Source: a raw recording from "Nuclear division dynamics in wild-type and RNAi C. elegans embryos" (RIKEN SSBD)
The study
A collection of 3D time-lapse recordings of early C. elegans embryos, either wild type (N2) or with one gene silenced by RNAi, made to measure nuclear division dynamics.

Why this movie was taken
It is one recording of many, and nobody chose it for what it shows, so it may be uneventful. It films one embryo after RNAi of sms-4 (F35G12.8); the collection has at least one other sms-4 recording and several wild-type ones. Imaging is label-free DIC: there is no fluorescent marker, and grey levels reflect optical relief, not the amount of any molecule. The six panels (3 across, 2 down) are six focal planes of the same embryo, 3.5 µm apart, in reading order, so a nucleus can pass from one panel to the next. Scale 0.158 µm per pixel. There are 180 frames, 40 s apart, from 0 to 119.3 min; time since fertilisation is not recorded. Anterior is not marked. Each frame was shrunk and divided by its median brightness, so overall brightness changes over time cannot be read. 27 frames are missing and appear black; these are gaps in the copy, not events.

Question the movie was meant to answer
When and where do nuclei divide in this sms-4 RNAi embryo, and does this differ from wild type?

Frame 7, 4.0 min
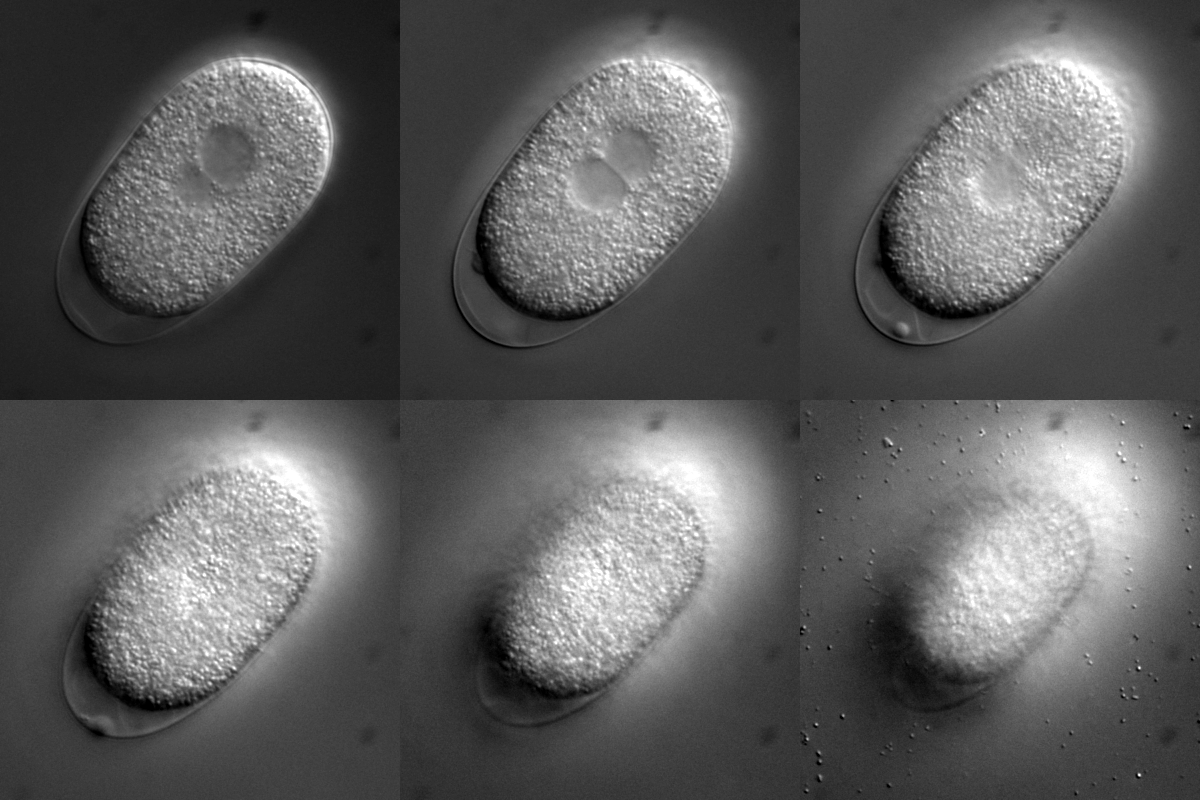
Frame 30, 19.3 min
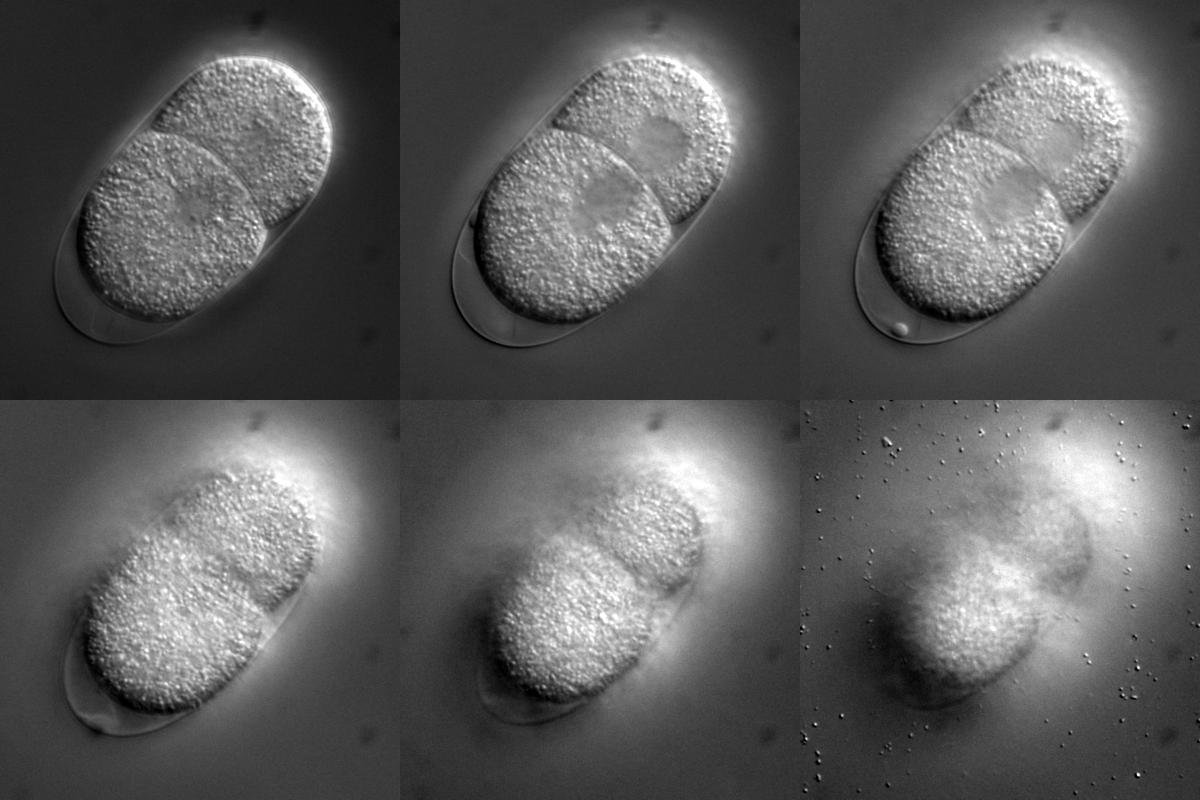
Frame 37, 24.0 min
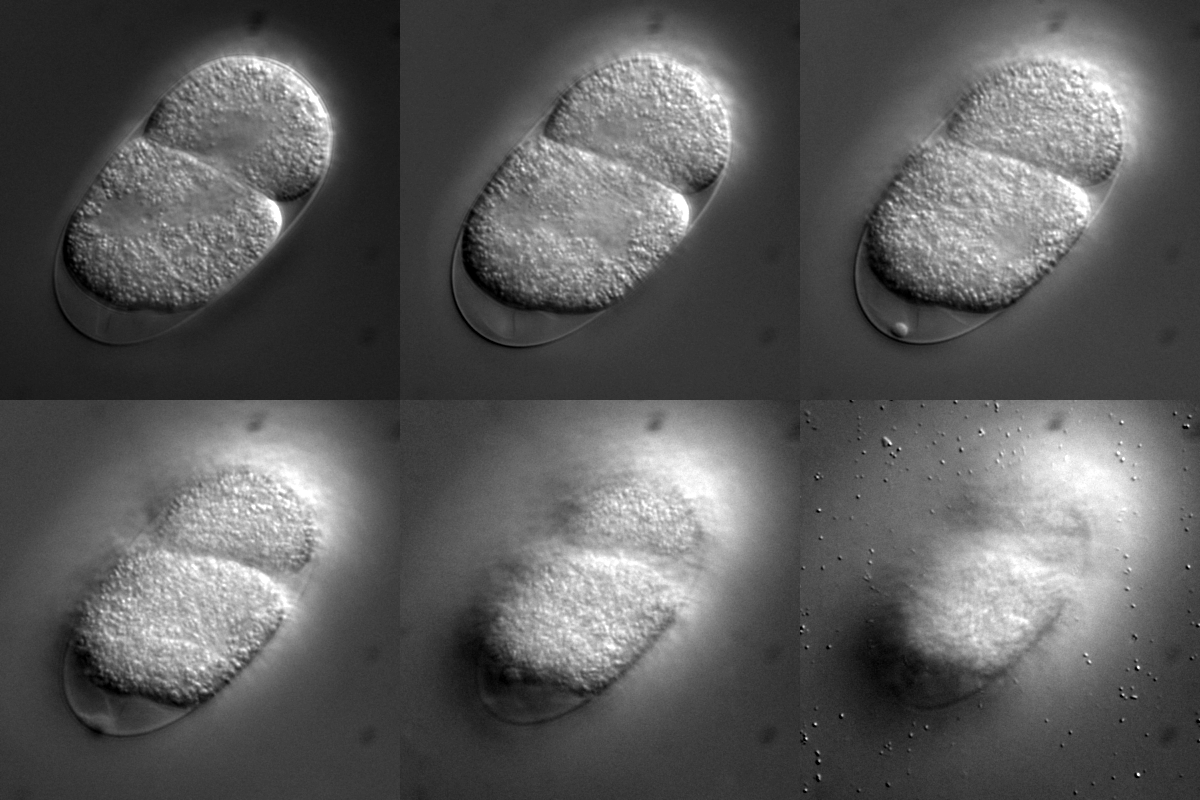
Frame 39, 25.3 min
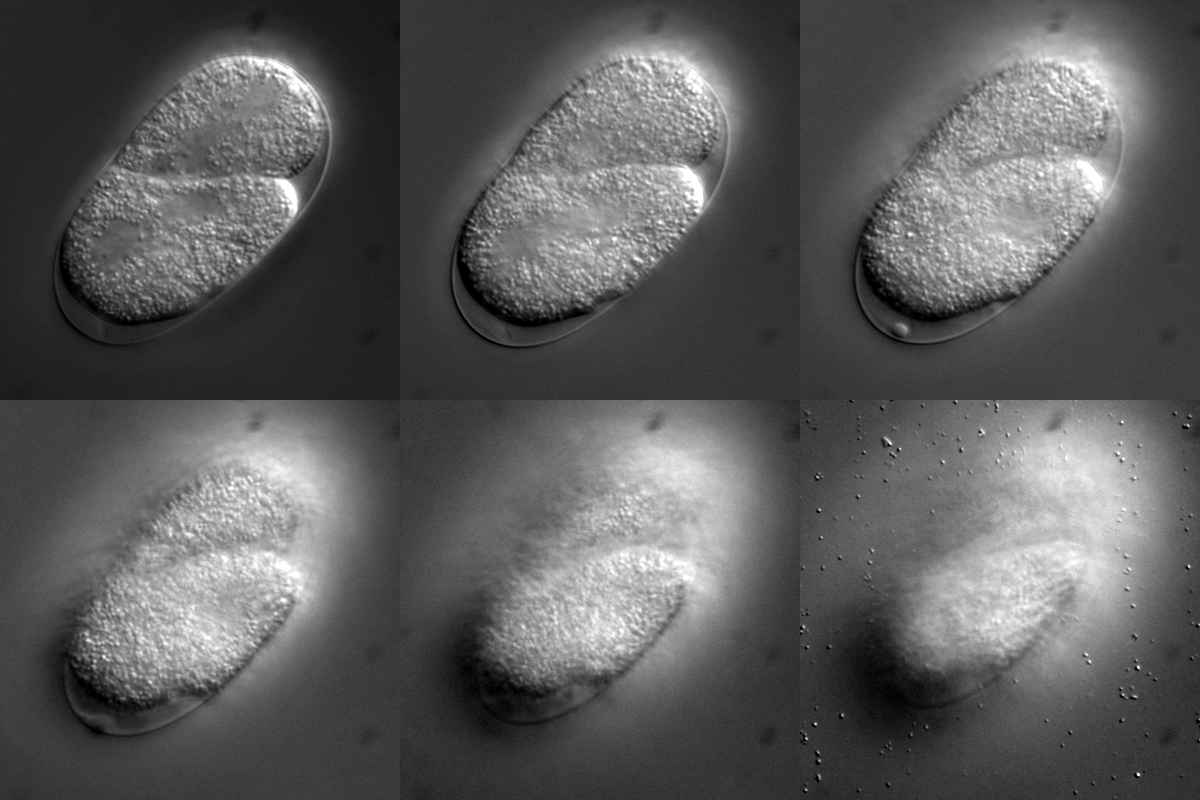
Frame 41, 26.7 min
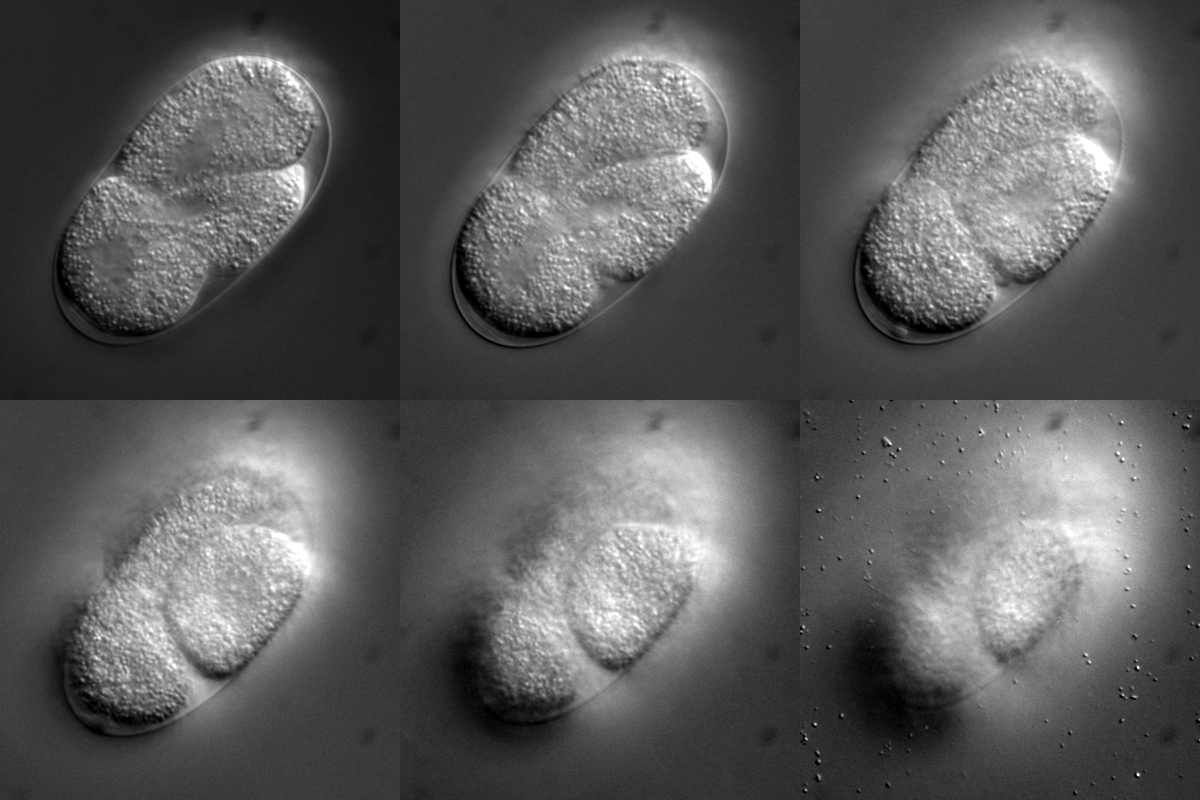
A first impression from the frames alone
First-cleavage daughter nuclei stay against the new membrane through interphase instead of centring. In the frames, after the 10 min furrow, a pair of nuclei lies beside the AB-P1 contact at 16.7, 19.3 and 20.0 min. Their centres are only about 9-11 µm apart, and AB's nucleus almost touches the membrane. The notes record wild-type nuclei reaching about 21 µm apart, and the other embryo from this RNAi also staying at 10-12 µm. F35G12.8 is probably smc-4, a condensin subunit, and condensin loss is known to leave anaphase chromatin bridged. Inference: a chromatin tether held both nuclei at the division plane while cytokinesis closed around it. If so, label-free nuclear spacing would be a simple readout of the segregation defect.

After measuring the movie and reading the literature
Sister nuclei stay close after smc-4 RNAi
In both worm embryos filmed after RNAi against a chromosome-packing gene, the two nuclei made by the first division stayed about half as far apart as in four normal embryos, probably because their DNA was not cleanly separated, although the DNA itself cannot be seen in these films.

What cannot be tested comes first. These films are label-free, so chromatin is not visible; there is no mock RNAi control; and only two embryos of this RNAi were available. The cause is therefore inferred.

What is seen is clear. In four of four wild-type embryos the daughter nuclei of the first division are 9-13 µm apart when first visible and move to 21-25 µm later in the two-cell stage. In two of two F35G12.8 RNAi embryos they begin 6-9 µm apart and reach only 10-13 µm. Late values do not overlap. Scale and z-step are shared, all six focal planes are kept, and depth changes a distance by about 1.1 µm at most, so projection does not explain it. Shrinking and brightness scaling cannot halve a distance, and missing frames only thin the sampling. Hand and refined positions differ by up to 2.6 µm, and refined values for the main movie are probably low; the gap of about 10 µm survives either way. The reading was not blinded.

The finding as written is too strong in places. The pair is clear from about f20, not f16. The nuclei drift apart in both RNAi embryos, and by f29-32 they are rounded and partly off the membrane. Contact with the membrane was judged by eye.

The likeliest cause is failed chromatin segregation (about 85%). F35G12.8 is smc-4 (established knowledge), a subunit of condensins I and II. The nearest paper opened, PMC4521082, reports massive anaphase bridging after smc-4 RNAi in this same division. In the main movie a clear aster-like zone lies in mid-AB while the nucleus sits at the contact, and the nuclei taper to the contact. One measurement goes partly against this: refined pole spacing was 17.7-21.5 µm in RNAi against 20.0-24.5 in wild type, with the main movie below wild type at three of three frames. The P1 pole is hard to place and hand seeds partly overlap, so a modest elongation defect may contribute, but it is smaller than the nuclear deficit.

A tether that holds the nuclei throughout interphase is not shown. Nuclei that reform at the plane and re-centre poorly would look the same, and bridges after capg-1 RNAi are reported to resolve eventually (PMC5820297). A dark line at the contact proves nothing, since wild type shows one.

The record reports no phenotype and no source paper was available. What is left as new is a spacing value in two embryos for a published segregation defect. A 'cross-eyed' class in older DIC screens is a lead from memory that a search did not find.

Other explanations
(1) Nuclei reform at the plane because chromatin lagged, with no lasting tether, and re-centre poorly. A variant of the main cause. FOR: slow outward drift, rounding by f29-32. AGAINST: nothing decisive. About 50%.
(2) Spindle poles separate too little. FOR: refined spacing 17.7-21.5 µm in RNAi against 20.0-24.5 in wild type; main is below wild type at 3 of 3 frames. AGAINST: the shortfall is a few µm, the P1 pole is poorly located, hand seeds partly overlap wild type, and the nuclear deficit is about 10 µm. Unlikely as sole cause, about 7%; a contribution is not excluded.
(3) Nuclear centring or centrosome attachment fails independently of bridging. FOR: aster zone apart from the AB nucleus. AGAINST: known condensin role only. About 5%.
(4) Viewing geometry, compression or measurement. AGAINST: same scale and z-step, depth changes about 1.1 µm at most. About 1%.
(5) Batch or generic RNAi effect. No mock RNAi movie; 2 embryos. About 2%.

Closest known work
NEAREST, PMC4521082 (opened): smc-4 RNAi in the C. elegans one-cell embryo gives defective condensation and 'massive anaphase bridging'; cytokinesis across excessive bridges is described as a 'cut' phenotype. Same gene and division. Differs: fluorescent histone, and no interphase nuclear distance in the passages read. Left as new: only a label-free spacing value in two embryos.
PMC5820297 (opened): condensin subunit depletion (hcp-6, capg-1) gives chromatin bridges; capg-1 bridges eventually resolve in wild type (n=5) and persist in lem-3. Different subunits. It speaks against assuming a permanent tether.
PMC8714079 (opened): hcp-6 RNAi gives anaphase bridges with slightly premature pole separation. Pole spacing here was not raised, so this is not matched.
PMC5373644 (opened): SMC-4 is shared by condensins I and II.
Bembenek 2013 (PMC3712122): not in the open collection, not read.
Memory only: early DIC screens score nuclei beside the furrow ('cross-eyed') as a segregation phenotype. A search did not find this.

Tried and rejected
Refined centroids alone: pulled off-centre in some overlays, so hand seeds are reported too. Direct sight of a bridge: a dark slit and tapered nuclei at main f26-27, but wild type 030218_01 f12 also shows a line at the plane, so not used as proof. Pole spacing: intended to exclude failed spindle elongation, but noisy and in part against it, so only a large failure is made unlikely. Not measured: nucleus-to-membrane distance, time of envelope breakdown, spacing after later divisions. Ids not in the open collection: checks. PMC1847674 opened, no relevant passage.

